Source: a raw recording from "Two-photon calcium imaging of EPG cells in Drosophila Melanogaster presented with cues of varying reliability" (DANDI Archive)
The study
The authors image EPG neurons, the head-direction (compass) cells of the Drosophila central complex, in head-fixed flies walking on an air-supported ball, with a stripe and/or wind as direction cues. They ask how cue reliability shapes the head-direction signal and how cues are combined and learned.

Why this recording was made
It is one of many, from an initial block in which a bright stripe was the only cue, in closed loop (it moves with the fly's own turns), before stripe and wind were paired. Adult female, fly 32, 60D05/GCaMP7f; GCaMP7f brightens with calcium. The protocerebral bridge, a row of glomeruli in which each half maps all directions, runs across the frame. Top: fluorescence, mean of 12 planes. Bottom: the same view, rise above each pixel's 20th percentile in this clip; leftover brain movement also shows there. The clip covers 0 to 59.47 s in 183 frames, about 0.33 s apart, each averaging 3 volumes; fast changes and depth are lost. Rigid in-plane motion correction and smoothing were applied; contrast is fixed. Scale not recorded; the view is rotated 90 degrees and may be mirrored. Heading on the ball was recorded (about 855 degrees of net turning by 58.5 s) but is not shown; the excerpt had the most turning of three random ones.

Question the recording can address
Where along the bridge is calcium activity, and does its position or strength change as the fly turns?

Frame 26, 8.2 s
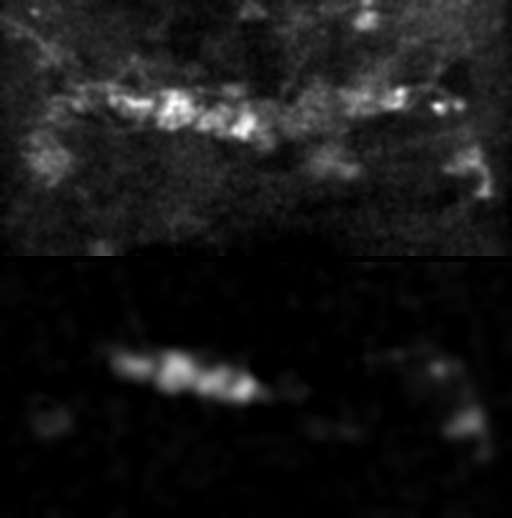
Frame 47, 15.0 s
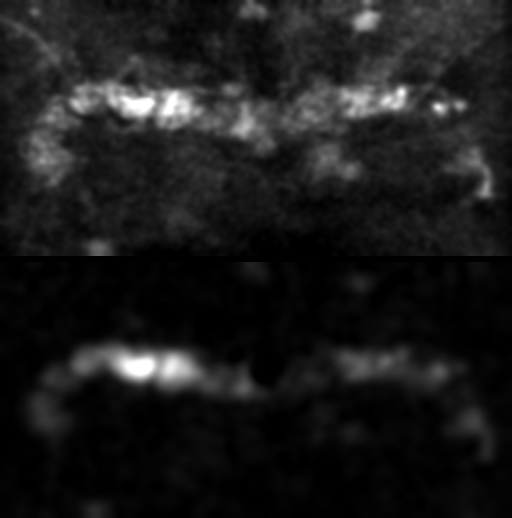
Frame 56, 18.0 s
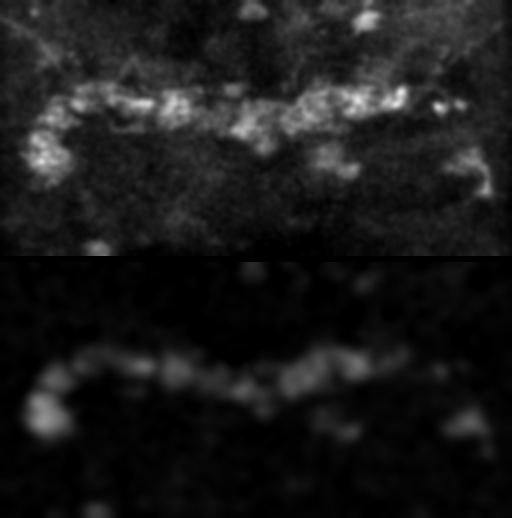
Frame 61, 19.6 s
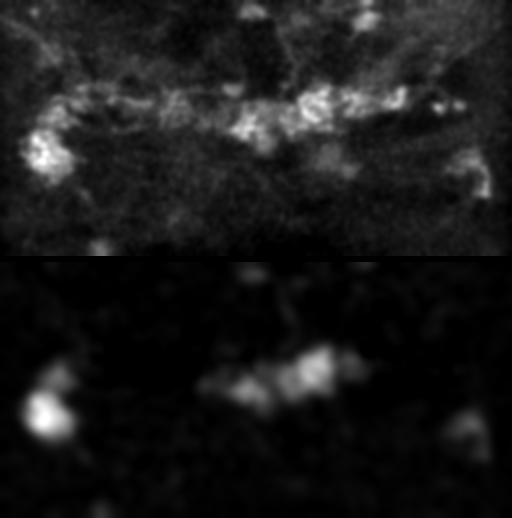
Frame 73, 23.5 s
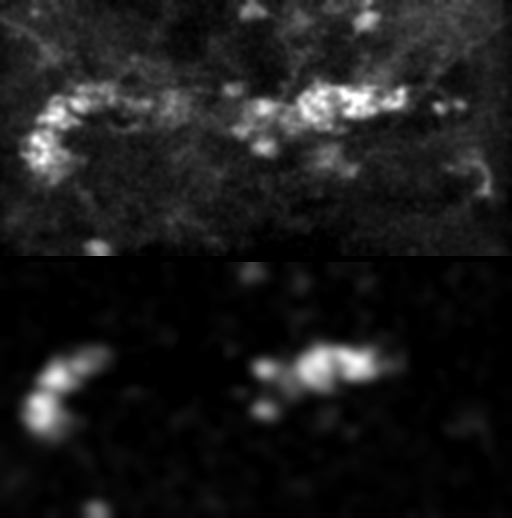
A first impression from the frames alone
The EPG bump dissolves into near-ring-wide low activity before a bump re-forms elsewhere (first episode). Frames: at 15.0 s calcium already extends faintly along most of the bridge beside a strong central peak. By 18.0 s nearly every glomerulus of both halves is weakly raised, with no dominant peak except a modest one at the curved tip. By 18.6-19.6 s the arch and central glomeruli are silent and a strong bump sits across the seam. Knowledge: a ring attractor with broad inhibition should hold one compact bump, so weak activity at almost all headings for about 1-2 s is not its usual state. Inference: inhibition or drive may briefly fail so that several headings compete, after which one wins. This would be a reset rather than a rotation. The turn of about 80 degrees (notes) is smaller than the displacement. Averaging three volumes could blend two alternating bumps into apparent spread.

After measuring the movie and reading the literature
Fly compass signal briefly spreads, then reappears elsewhere
Twice in one fly's one-minute recording, the compass neurons stopped pointing in one direction for about one to two seconds: activity spread around the whole map at roughly unchanged total strength, and a single peak then re-formed far away (in the first case about 170 degrees, when the fly had turned only about 95).

The tests that would settle the mechanism (unaveraged volumes, single planes, full-rate ball velocity and stripe position) cannot be run on this clip. What follows is a description of two episodes in one movie of one fly, with an inferred cause.

EPG neurons normally hold one bump of activity, repeated in each half of the protocerebral bridge, whose position stands for heading. Tracing the bridge gave the expected duplicated map and, for most of the minute, one compact bump.

The reported break is real. From 15 s the bump broadened. At 17.0-18.0 s the population vector fell to 0.05-0.13 against a median of 0.52, in both halves. By 18.6 s it was 0.45, with the peak about 170 degrees on (or 190 back), while heading changed about 93 degrees. A second, shorter episode occurs at 54 s. Image shifts are negligible; background rose 9-12% but stayed up after the bump re-formed.

Activity is spread, not low: the bridge total is unchanged. That gives no support to a simple failure of drive or of inhibition. In episode 1, two bumps predict the opposite half best in 10 of 11 frames, and one bump fails in all 11. But two wide opposed bumps are nearly flat, and in frames 53-55 a uniform ring does as well. The halves disagree on the peaks in 2 of 11 frames. In episode 2 two bumps are clearly best in only 2 of 5 frames. A fixed mixture of the before and after profiles also fits poorly.

An instant jump blurred by GCaMP decay would last about 0.65-1 s. That is too short for episode 1 (2 s) but sufficient for episode 2. A direct sweep does not dissolve the bump deeply enough; only a sweep with an extra full turn comes close. Alternation inside each three-volume frame remains open.

None of five other movies gives a clean repeat. Fly 42 spread during a fast turn with raised total activity; fly 32 with wind shows a weak version; fly 31 has none; fly 30 only fades while standing; fly 47 is too noisy.

The source discards time points with poor bump fits, and in the passages read I found no account of their dynamics. The nearest work opened, PMC9286743, models large displacements in which a new bump emerges before the old one vanishes and credits similar effects to earlier fly experiments. Mouse resets instead rotate without secondary bumps. This is best read as a probable spontaneous case of a known kind of jump. The ring-wide spread is shown; coexistence of two bumps is inferred.

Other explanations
1) Collapse to a near-uniform state, then re-formation: the reader's failed inhibition or drive (about 20%). For: flat ring fits the core of episode 1 and frames 167-169 as well. Against: total activity neither falls nor rises; two lobes are favoured on the way in and out of episode 1. Constant total does not exclude a balanced change in both.

2) Instant jump plus slow GCaMP decay (about 13%). Fastest drops in this movie give effective tau 0.68-0.97 s. A simulated instant jump then gives about 0.65-1.0 s under 40% PV (tau 0.8-1.2 s). Too short for episode 1 (2.0 s); it matches episode 2 in duration (1.0 s) and depth (0.18 of baseline; simulated 0.13-0.21).

3) One bump sweeping fast (about 8%). A simulated 170-deg sweep in 1 s leaves 46% (tau 0.8 s) or 33% (tau 1.2 s) of PV; observed 9%. Sweeps with an extra full turn in 2 s do come close (1.3-2.0 s under 40%, minimum 4-24%), so only these survive; the recorded turn was about 95 deg, sampled every 1.5 s. Control: during a real turn of about 110 deg at 37.5-39 s PV stays near 0.55 on the plot.

4) Motion, depth or display artefact (about 4%): see a check checks. Simulations used a generic bump shape, not one fitted to this fly.

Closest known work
NEAREST: PMC9286743 (opened, passages), a fly ring-attractor model. For displacements over about 90 deg the new bump emerges first and the old one then disappears, a 'jump'; it says similar effects were seen by Seelig & Jayaraman 2015 and Kim et al. 2017. Same: hand-over between distant positions. Differs: imposed stimulation, whereas here a single closed-loop stripe and no scheduled cue shift. What is left as new: two episodes in one fly, with their duration and preserved total activity.
- PMC5306390 (opened, passages): PB spiking model; summarises that the real bump jumps between two identical stripes and fades while the fly stands, and simulates spontaneous shifts. Differs: no measured ring-wide transition at constant total.
- PMC10060160 (opened, passages): mouse resets are continuous rotations without secondary bumps; fast resets come with a larger drop in network gain. Differs: no drop in total here.
- PMC12321575 (source, opened, passages): discards poor fits.
- PMC13450861 (opened, passages): bump movement under uncertainty; no such event found.
- Seelig & Jayaraman 2015 and Kim et al. 2017 were not found in the open search; known here only through the papers above.

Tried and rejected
- 'Low activity': rejected, total bridge signal is at its usual level.
- Fixed before/after mixture: R2 0.10-0.76 at frames 52-56; rejected as a full account.
- Corrective reset to the stripe: not supported. Offset in episode 1 goes from about 145 to about 220 deg, away from the initial 110-130; in episode 2 from about 350 back to about 100. One each way.
- Fitted width as a detector: 71-176 deg in successive frames when amplitude is near zero; PV length used instead.
- PV detector in fly 47: not specific.

COULD PROCESSING HAVE MADE IT? Averaging three volumes can blend fast alternation within a frame and cannot be excluded as a source of apparent coexistence; alone it cannot explain six successive broad frames (18 volumes) from one compact, slowly moving bump. The 12-plane mean hides depth, so a change confined to some planes is untested. The bottom panel's 20th-percentile baseline was avoided by using the top panel. The excerpt was chosen for most turning, so no event rate can be given.

